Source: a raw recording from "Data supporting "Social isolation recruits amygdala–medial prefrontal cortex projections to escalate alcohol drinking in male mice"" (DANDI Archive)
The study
The authors image neurons of the basolateral amygdala (BLA) or medial prefrontal cortex in male mice before or during social isolation, in a cued two-bottle task or a resident-intruder task. They ask how isolation and the BLA-prefrontal pathway affect alcohol drinking and neural responses to alcohol and social contact.

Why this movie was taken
It is one recording of many, not chosen for what it shows. Freely moving mouse Cohort13b-M2-2, during social isolation, is offered 10% sucrose and water in trial 1 of 30, without optogenetic stimulation. A one-photon miniscope views prelimbic cortex through a GRIN lens; GCaMP7f brightens when a neuron is active. Left: background-filtered fluorescence. Right: each pixel minus its 25th percentile in this clip (a difference, not dF/F; black is at or below -4 raw units). The clip runs 0 to 59.7 s in 200 frames, about 0.3 s apart, each averaging 3 raw frames. Cue light: 9.8 s, signalling about a minute of access. Water licks: 4, 13.1-16.3 s; sucrose licks: 140, 22.5-39.8 s. Motion and bleaching are uncorrected, so tissue shifts can mimic signals. Scale not recorded; orientation may be rotated or mirrored.

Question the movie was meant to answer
Does prelimbic activity change around the cue, water licking or sucrose licking, and if so when and in which cells?

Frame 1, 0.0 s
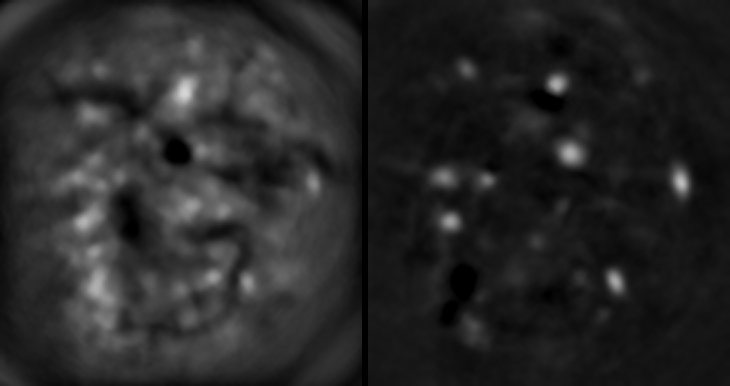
Prelimbic cortex, part of the medial prefrontal cortex, helps a mouse weigh cues and rewards when choosing what to do. Its neurons fire sparsely: spikes open voltage-gated calcium channels, calcium enters the soma, and GCaMP7f binds it and brightens, then fades over hundreds of milliseconds or more as calcium is cleared. The signal is therefore a smoothed trace of spiking, probably weighted toward bursts. Dark, branching channels in the filtered view are probably blood vessels absorbing light between patches of labelled cells, and out-of-focus neuropil contributes to the haze.

The trial will test whether this network responds to the cue light at 9.8 s, then to water and to sucrose, which differ in taste and reward value.

Now, before any cue or lick, the network is already active, but in few cells: about eight compact, soma-sized spots stand above their own low baseline, scattered across the field, while most tissue stays near its baseline. This is ongoing activity, perhaps linked to movement, arousal or waiting. Two areas, one beside an active cell and one in the lower left of the tissue, sit well below their usual level; they may be neurons that become more active later, or tissue displacement. One frame cannot separate these, or show whether the bright cells are rising or decaying.

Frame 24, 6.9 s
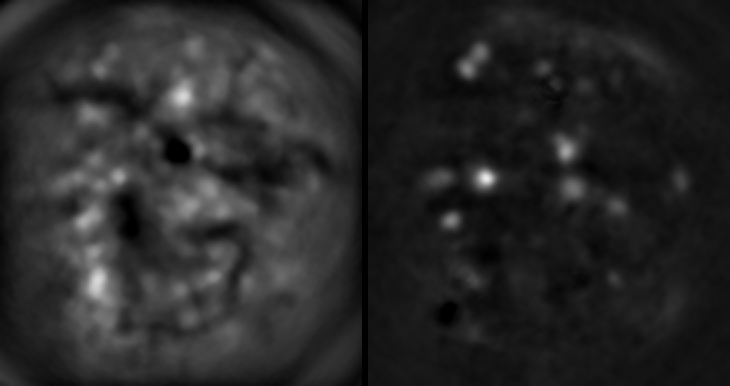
Before the cue, prelimbic activity passes between small groups of neurons while the network as a whole stays quiet. Two neighbours on the left brighten together by about 1 s, lose half of that rise within 2 s and then fade slowly, as expected of a burst that loads calcium and then clears. The active cells near the right edge and lower right also fade, so the first frame caught them late in their transients.

Others take over: an upper-left neuron brightens by 2.4 s and its neighbour by about 5 s, and a cell just right of the left pair fades, then climbs steeply from 4.5 to 6.9 s. A source bordering the central vessel on its right, bright in the first frame, fades and returns by 6.6 s. With no cue or licks yet, this turnover is a baseline for judging later responses; its behavioural cause is unknown.

Both low areas now look like neurons below their usual level. The upper one fills within 2 s as a cell there bursts, and the upper part of the lower-left one begins to fill by 6.9 s; its lower part stays silent. The field shifts sideways by less than a twentieth of a cell's width, too little to make them. A banded flicker across the whole field at 3.6 to 3.9 s is separate, perhaps a focus change or a brief neuropil signal.

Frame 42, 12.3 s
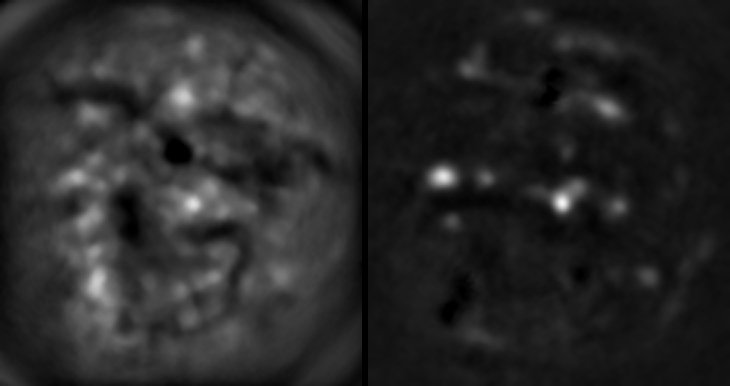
Activity is handed to a new central group before the cue, and the cue is followed by changes in only a few cells. Just below the central vessel, a neuron switches on from about 6.9 s and peaks near 8.4 s, as a neighbour to its right also brightens. Both precede the light, so it cannot have driven them. Meanwhile the left neuron that had climbed by 6.9 s decays over more than 5 s.

The best candidate for a cue response is an elongated upper-right source, flat until about 9.9 s, rising by 10.2 s and peaking at 12.0 s. A cell touching the central neuron also steps up from 9.9 s, but it had been rising and falling since about 5 s. Between 10.2 and 11.1 s, dark bands spread along the vessels across the whole field. The same pattern appeared at 3.6 s without a cue, so it is not specific to the light; as the sideways shift stays tiny, a focus change as the mouse moves or a brief neuropil signal is likelier.

The far-left neuron jumps between 11.1 and 12.3 s, before the first water lick, perhaps during approach. It had also burst near 0.9 s, so it is not tied to the cue. The central neuron rebrightens, suggesting renewed firing. The lower-left low area spreads again as its upper cells fade, while its lowest cell remains silent.

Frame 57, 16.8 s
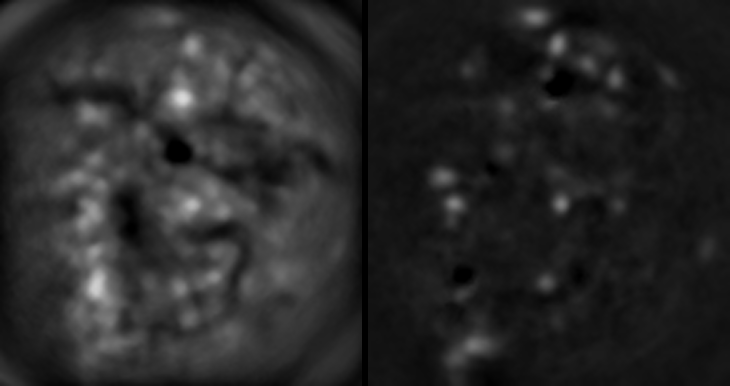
Water licking begins without a network-wide surge: a few prelimbic neurons switch on while those active before it wind down. The far-left and central neurons dim smoothly across the bout, so their firing probably falls or stops as calcium is cleared. The far-left neuron peaked before the first lick, so it does not track licking itself; approach or anticipation remains possible.

Two neurons near the upper edge strengthen by 14.4 s, but both had begun to rise at about 12.0 to 12.3 s. Nearer the licks, a cell in the lower-left low area jumps between 12.6 and 13.2 s and its silent lower neighbour steps up by 13.5 s, both around the first lick at 13.1 s. An upper-left cell rises from 13.5 to 14.1 s, although it also fired near 1.8 s. The cell just below the far-left neuron brightens steeply between 14.1 and 15.3 s, then declines, and had been quiet until now. New cells start no faster than before the bout, so one bout cannot show that water caused any of them.

The dark spot that returns in the lower left by 15.3 s is probably a cell falling back below its usual level, because the tissue barely shifts sideways. From 16.5 s, just after the last lick, small upper-right spots start to rise, and their compact shape favours firing.

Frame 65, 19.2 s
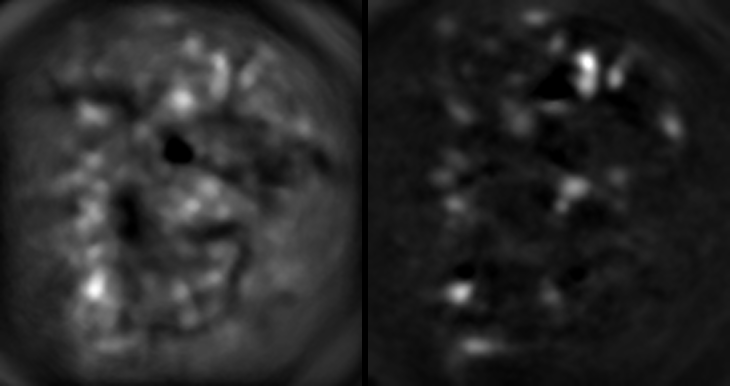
As the water bout ends, the network recruits a new group of prelimbic neurons, mostly near the upper right, more than 3 s before the first sucrose lick. Two neighbouring neurons there start to rise together at about 16.5 s, within 0.3 s of the last water lick. The outer one peaks near 18.0 to 18.3 s and fades, the inner one climbs until about 19 s, and a source touching its lower side joins from 18.3 s. The common start suggests a shared drive rather than firing passed from cell to cell. Fainter sources on both sides of the field rise from about 17 s.

A cell touching the central neuron switches on between 16.8 and 18.0 s and stays bright, while the central neuron itself grows little, so neighbours are recruited independently. The upper far-left neuron keeps fading. This activity may accompany leaving the water spout or seeking sucrose, but no tracking confirms that, and ongoing turnover alone could produce a cluster of this size.

The lower-left cell brightens sharply between 18.3 and 19.2 s. This is a compact burst, and the dark spot above it is a neighbour still below its usual level. The banded flicker seen at 3.6 and 10.5 s returns across the field at 19.2 s, again without a cue or lick.

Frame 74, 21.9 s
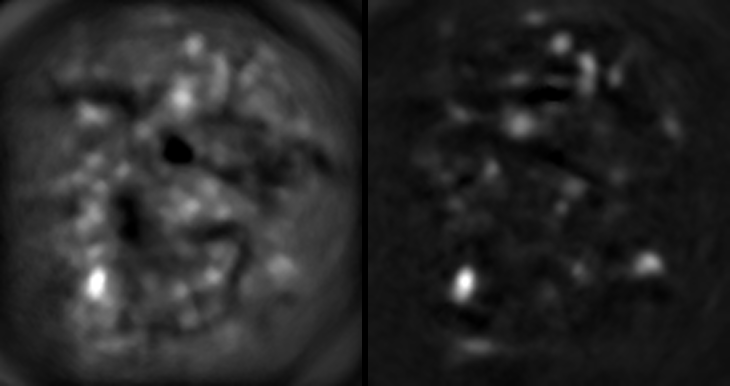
Just before sucrose contact, the prelimbic network swaps its active cells again: the upper-right and central groups wind down while other, widely separated neurons switch on. The central pair fades steadily after about 20.1 s, and the upper-right group also dims, consistent with reduced firing and calcium clearance.

A lower-right neuron is almost silent until 20.1 s, climbs to about 21.6 s and then levels off. A neuron just above and left of the dark central vessel, already faintly active, strengthens over the same period. Both start rising about 2 s before the first sucrose lick at 22.5 s, so sucrose taste cannot have driven them; approach or anticipation is possible, as is ongoing turnover.

The strongest recruit is in the lower left. The cell that stayed below its usual level while its neighbour fired at 19.2 s now surges from about 20.7 s to near the top of the display range, as that neighbour declines. The apparent flip of the dark area is this exchange between two overlapping neurons; the tissue shifts too little sideways to produce it. This burst also begins well before contact. A small left-central spot is too faint to call.

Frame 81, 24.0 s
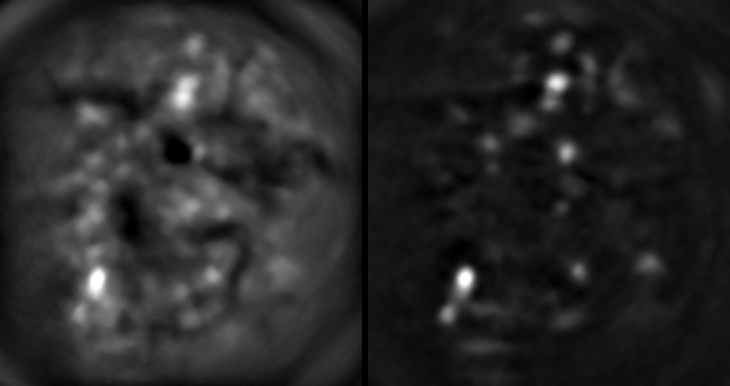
As sucrose licking begins, the prelimbic network again changes its active members rather than surging. The clearest recruit is a neuron above the central vessel, which starts rising at about 21.6 s, climbs to 23.7 s and stays bright. Its rise begins almost 1 s before the first lick at 22.5 s, so taste cannot explain its onset, though sucrose contact could have boosted it. A source in the same place was bright in the first frame, so it is not exclusive to sucrose.

A neuron bordering the central vessel on its right rises from about 23.1 s and is still growing at 24.0 s. It follows contact, but a source at nearly the same place also fired at 0.0 and 6.6 s, before the cue, which weakens it as a sucrose response. A left-central cell rises from 23.4 s, and an upper-left one begins to rise at about 23.7 s. About seven cells start within 1.6 s of the first lick, where turnover alone would give about four, a difference chance can still explain.

The lower-right neuron and the one above and left of the vessel, both recruited before contact, now fade, fitting approach or anticipation better than consumption. The lower-left cell gains a bright companion from about 22.2 s. This is the cell that stepped up around the first water lick, so it may respond when licking starts; displacement is too small to create it.

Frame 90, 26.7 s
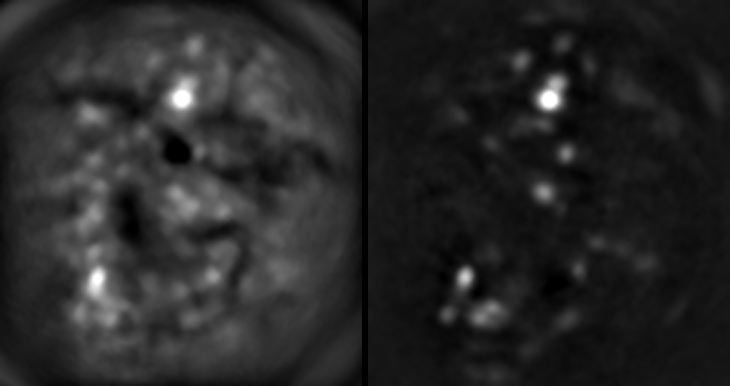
As sucrose licking continues, separate prelimbic neurons are recruited one after another, while the network as a whole stays sparse. The strongest recruit touches the lower side of the neuron above the central vessel. It is faint at 23.4 s, climbs steeply to the top of the display range by about 25 s and is still there at 26.7 s, while its neighbour dims, so the two fire independently. Because its rise starts over a second into the bout, sucrose taste, swallowing or licking movement could each have contributed, as could chance turnover; a smaller burst there near 1.8 s came with no licking. The mouse averages about eight licks per second, too fast for this signal to show lick-by-lick firing.

The neuron bordering the vessel fades from about 25 s although licking continues, so it does not report consumption steadily. Upper left of the strong recruit, another neuron that was quiet before the bout has been stepping upward since about 23.7 s. A cell in the central group appears by 25.8 s and peaks near 26.7 s. A lower-left-central source rises at the same time, and its size and persistence favour a firing neuron. The long-bright lower-left cell and the lower-right neuron fade.

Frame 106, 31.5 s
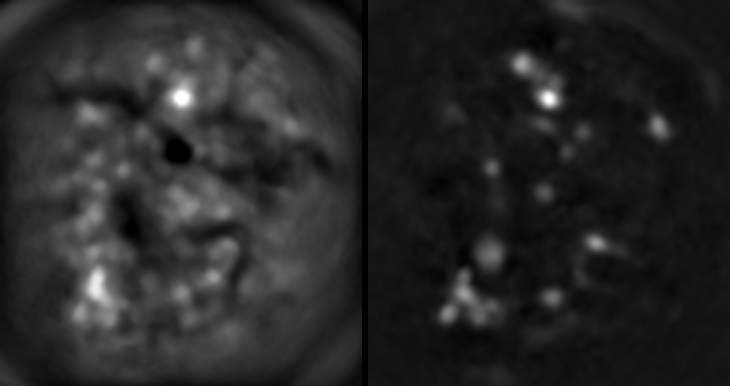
Midway through sucrose licking, the prelimbic network keeps replacing its active cells, so continued drinking does not hold one fixed group on. A neuron in the lower right switches on between 27.6 and 28.5 s and then declines slowly through 31.5 s, slowly enough that some firing may continue. The thin tail leaving it could be a dendrite filling with calcium. The curved streak below follows a vessel edge; with almost no sideways shift, it is more likely another labelled process or an out-of-focus cell.

Meanwhile the central cell fades. The strong recruit above the vessel looks constant only because it is at the top of the display range: its dimmer flank peaks near 25.8 s and then declines, with a small bump near 30 s, as a burst with slow clearance would. Its upper-left neighbour never reaches that ceiling and keeps climbing in steps. Quiet before the first sucrose lick, it is now the best candidate for activity sustained during consumption.

A second group rises around 30 to 31 s: a far upper-right neuron, a left-central one, a lower-central one and two lower-left cells. A broad, blurred source above the lower-left cluster joins them, probably an out-of-focus cell. No cue or bout boundary explains this timing, and turnover alone gives such clusters.

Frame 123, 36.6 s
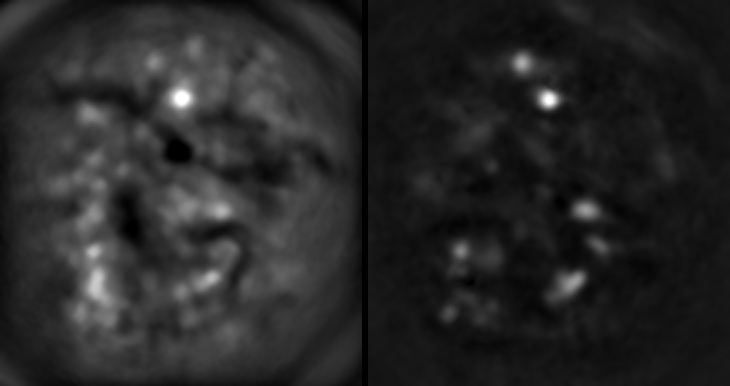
As sucrose drinking continues, most of the second group dies away while two neurons above the central vessel remain bright for different reasons. The strong recruit fades to a low near 33.6 s and bursts again to about 35.4 s, so it shows two separate bursts rather than unbroken firing. Its upper-left neighbour climbs to a broad peak near 33 to 35 s. A rise lasting about 10 s needs continued or repeated firing, though sucrose, licking movement and internal state cannot be separated. The far upper-right and left-central neurons fade during the same licking.

In the lower centre, one neuron peaks near 32.1 s and dims as its upper-right neighbour climbs to about 34 s. That neighbour lies near the curved streak, so the streak may have included its early firing. By 36.6 s a third source between them has begun to brighten, which blends the pair into one elongated shape.

A cell left of the blurred source brightens between 32.4 and 34.5 s, then declines. A right-central neuron, faint since 33.3 s, climbs steeply after 35.4 s. The background is at its steadiest during this drinking, as expected if the head is held at the spout, so these changes are probably firing rather than movement.

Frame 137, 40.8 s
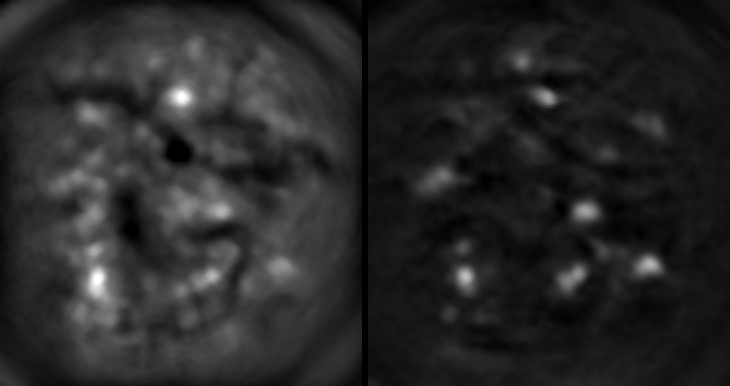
As sucrose drinking ends at 39.8 s, the prelimbic network changes members again, but without an abrupt network-wide switch-off. The strong neuron above the central vessel has been fading since its second burst near 35.4 s, as calcium clearance would predict, so its dimming needs no fall in motivation. Its upper-left neighbour, which had climbed through the bout, also falls slowly from about 36 s, some 4 s before the last lick; satiety or waning motivation could contribute, but so could the end of its last burst.

The right-central neuron peaks near 37.5 s and decays slowly. Above it, one neuron switches on by 38.4 s and fades; a far upper-right one peaks near 39.3 s.

The clearest change near the bout's end is the lower-right neuron that had fired about 2 s before the first sucrose lick. It starts again at 39.6 to 39.9 s, as licking stops, and climbs through 40.8 s. Moving to and from the spout would explain both bursts better than taste, although chance turnover could too. The far-left neuron and the lower-left cell jump between 40.2 and 40.8 s. These are compact rises far larger than the tiny sideways shift could produce, and the lower-left low area vanishes because its cells are now active.

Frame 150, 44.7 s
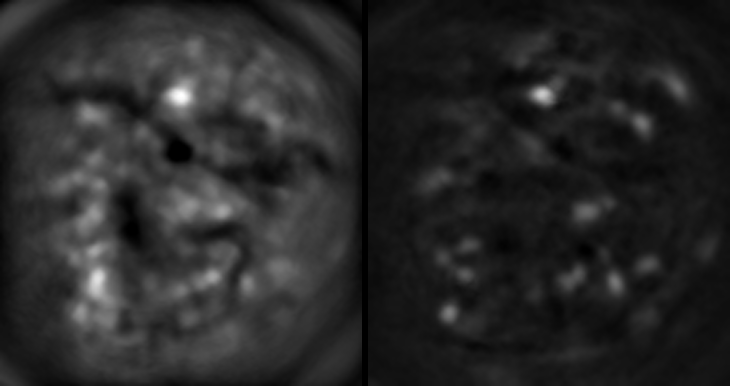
After the last sucrose lick, the prelimbic network keeps handing activity between small groups of neurons, so the end of drinking does not silence it. The lower-right neuron that switched on as licking stopped fades from about 41.4 s, fitting a brief post-drinking burst as well as chance turnover. A cell to its lower left rises from about 41 s, peaks near 42.6 s and declines, while a small neighbour of the fading right-central neuron rises and falls slightly later.

A bright cell above the central vessel strengthens from about 41 s to 43 s and stays bright, but it is not the strong recruit of the drinking period. Its centre lies about half a cell's width to the upper left, and the recruit's far side does not rebound. A touching neuron has therefore begun firing after drinking, while the recruit itself stays dim. The upper-left neighbour that had climbed during drinking keeps sinking toward its earlier level.

The far-left neuron dims smoothly over about 3 s, as calcium clearance would predict, so its earlier jump was firing. Upper-right cells rise from about 42 s, followed by an elongated source at the outer edge that rises to 44.4 s, most likely a blurred cell or a process.

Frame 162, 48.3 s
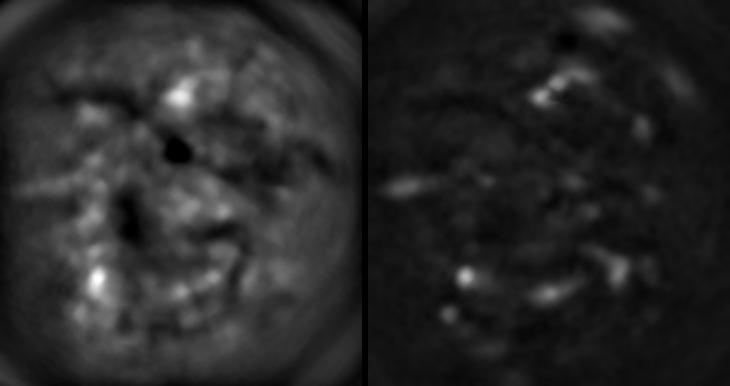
Several seconds after drinking, the prelimbic network is still replacing its active cells, and the clearest firing stays above the central vessel. The bright neuron there peaks again near 46.5 s and then dims, while a touching upper-right neighbour, faint at 44.7 s, strengthens by 45.6 s and remains bright. That neighbour lies where a neuron rose around the first sucrose lick, so it fires here without licking. Their different time courses mark two cells firing independently. The arc extending beyond them appears within about 1 s and fades over several seconds, as a calcium signal would, so it is probably a blurred cell or process.

The right-central neuron and the small cells above the lower-left cluster fade, consistent with calcium clearance. A curved streak along the lower-right vessel edge rises from 45.3 to 46.5 s and also fades slowly, more like a labelled process or out-of-focus cell than displacement. By 47.7 s a compact source stands out at its lower end, probably a neuron. An elongated lower-central source also grows.

The sharpest change comes last: the long-bright lower-left cell jumps between 47.7 and 48.3 s, probably a new burst. A far-left streak growing from 47.4 s could be a blurred cell or a process. No licking explains these onsets.

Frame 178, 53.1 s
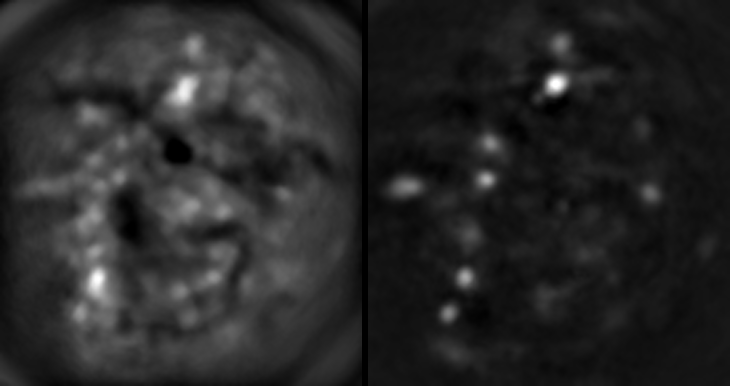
More than 13 s after the last sucrose lick, the prelimbic network drops one set of active neurons and then recruits a small, scattered set almost together. The lower-left cell peaks around 49.2 to 49.8 s and decays over more than 3 s, as expected of a burst followed by calcium clearance. The lower-central and lower-right sources fade by 50.7 to 51.6 s. The banded flicker seen at 3.6, 10.5 and 19.2 s crosses the field again near 50.4 s, so faint changes at that moment are hard to read.

Above the central vessel, the pair's lower-left member dims, while its upper-right neighbour dips, then climbs steeply from 51.6 to 53.1 s, strengthening the case for two cells. A left-central neuron rises by 52.2 s. By 53.1 s, its upper neighbour, an upper-edge cell and a right-side cell have joined. Their compact shapes and continued growth after the flicker favour firing. No licking aligns them, and ongoing turnover alone would often give as many starts in this time.

The far-left streak condenses into a lasting oval, more likely a blurred cell than displacement. The lowest left cell rises from 50.1 to 51.0 s; it has done so repeatedly at the same place and with a similar slow decay, so this is firing.

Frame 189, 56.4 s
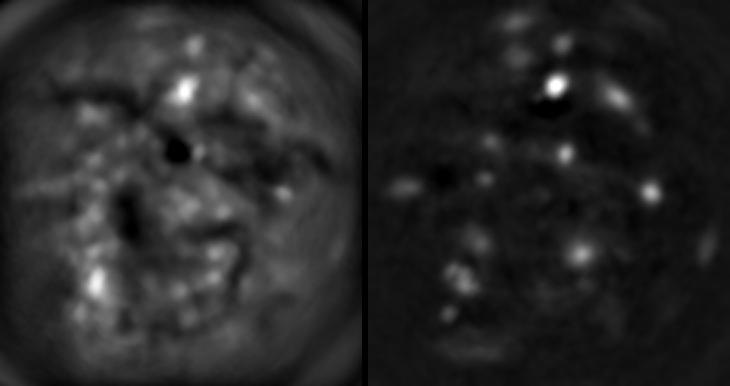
More than 14 s after drinking, prelimbic neurons keep trading places: the left-central pair recruited by 53.1 s dims over about 3 s, as calcium clearance would predict, while others take over. The right-side cell climbs to about 55.2 s and stays bright, and a lower-central neuron, barely visible at 53.1 s, rises gradually to about 55.8 s.

The most informative recruit borders the central vessel on its right. It is almost absent at 54.3 s, bright by 55.2 s, and dims slightly afterward. It lies where a neuron rose soon after sucrose licking began and where a source fired before the cue, so it does not depend on licking or sucrose.

The neuron above the vessel looks steadily bright only because it is near the top of the display range; its flank peaks near 54 s and is already declining, as after a burst. The dark patch beneath it is the strong recruit of the drinking period, now below its usual level, deepened by the filtering around a very bright neighbour. An elongated upper-right source and blurred upper-edge sources grow from about 54.3 to 55.2 s onward, probably from firing in cells out of focus, because the tissue shifts very little sideways. The lower-left cell's new companion is too faint and close to separate.

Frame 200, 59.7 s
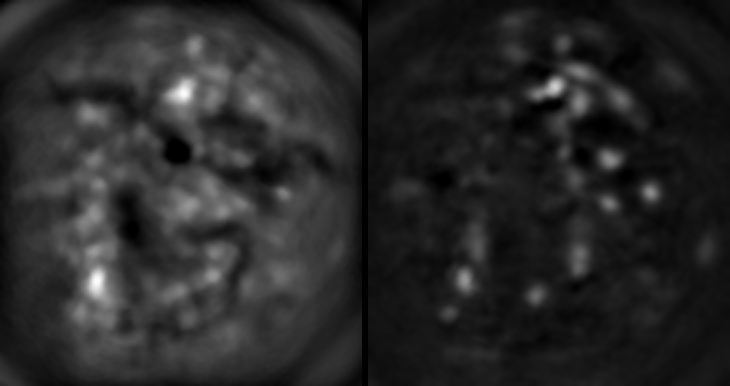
Twenty seconds after drinking ended, the prelimbic network is still turning over its active cells, though a change across the whole field clouds the last second. The neuron bordering the central vessel fades steadily over about 3 s, consistent with a brief burst and calcium clearance. The neuron above the vessel also dims gradually, while the right-side cell stays bright.

A cell near the bottom centre grows from about 58.5 s and is probably firing. Right of the vessel, one neuron emerges at about 58.8 s and another slightly later, and both strengthen by 59.7 s. Their compact shapes favour firing. The arc, vertical streaks and dark patches around them are harder to read: the sideways shift remains tiny, so a focus change or blurred sources are likelier than displacement. The lower-left cell bursts again between 57.0 and 57.9 s and outshines its companion, so the pair appears as one spot.

Across this single trial, scattered cells changed around cue and licking, but similar turnover occurred without either. The upper-left neuron that climbed through sucrose drinking is the exception worth testing, and only repeated trials could link it to sucrose.

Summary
Prelimbic neurons fire sparsely. Spikes admit calcium, which brightens GCaMP7f, and the signal typically halves in about 3 s here. About eight cells were active at 0.0 s, and small, changing groups took turns throughout. The tissue shifted sideways by less than a twentieth of a cell's width, so most local changes, including the dark areas in the lower left, are neurons above or below their usual level. Before the cue, a central neuron switched on from 6.9 s; after it, an elongated upper-right source rose from 10.2 s and the far-left neuron jumped at 11.1-12.3 s. During water licking (13.1-16.3 s) the cell below the far-left neuron brightened, and an upper-right group started at 16.5 s as licking ended.

Around the first sucrose lick (22.5 s), scattered neurons rose, some about 2 s before contact. A strong neuron above the central vessel burst near 25.8 s and again near 35.4 s. Its upper-left neighbour, quiet until then, climbed in steps from 23.7 s to about 34 s and sank after 36 s. At the end of drinking a lower-right neuron fired at 39.6-41 s, as it had before sucrose contact. Turnover continued to 59.7 s.

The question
Partly. Individual prelimbic neurons changed around each event, but no network-wide response appeared: new cells did not start more often at the cue or lick times than chance allows. The best cue candidate is the upper-right source (10.2-12.0 s). The far-left neuron (11.1-12.3 s) fits approach, but it also fired at 0.9 s. The cell below it (14.1-15.3 s) is the best water candidate. The best sucrose candidate is the upper-left neighbour of the strong recruit (23.7-39.8 s; bright at 33.9 s): it was quiet beforehand and matches the bout more closely than time-shifted activity of any cell usually does, though it began to fall about 4 s before the last lick. The strong recruit is weaker evidence, having fired before the cue, and so is the cell bordering the vessel (23.1 s), which fired before the cue and again at 55.2 s. In rats, many medial prefrontal neurons change firing with licking [PMC3622888]; one trial here cannot separate taste, licking and motivation.

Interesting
1. Three touching neurons above the central vessel fired at different times: an upper one around the first sucrose lick (21.6-24 s) and again at 51.6-54 s, a lower one during drinking (23.7-36 s), and an upper-left one after it (41-48 s). Close neighbours may receive different inputs. Fairly sure they are separate, from their different centres; overlapping light limits the time courses. Two-photon imaging would test it.

2. One neuron upper left of that trio climbed for about 10 s of drinking (23.7-34 s). Silencing rat medial prefrontal cortex shortens sucrose licking bouts [PMC4375994], so such activity could help sustain drinking; it could equally follow licking movement or posture. Sure of the rise, unsure of its cause. All 30 trials, with water and varied sucrose concentration, would test it.

3. The same banded flicker crossed the field at 3.6, 10.5, 19.2 and 50.4 s and was absent during sucrose drinking. It is not a sideways shift. It may be a focus change with head movement, since the head is probably held still at the spout, or a brief neuropil signal linked to arousal. Low confidence between these. A head accelerometer and a calcium-independent fluorophore would separate them.

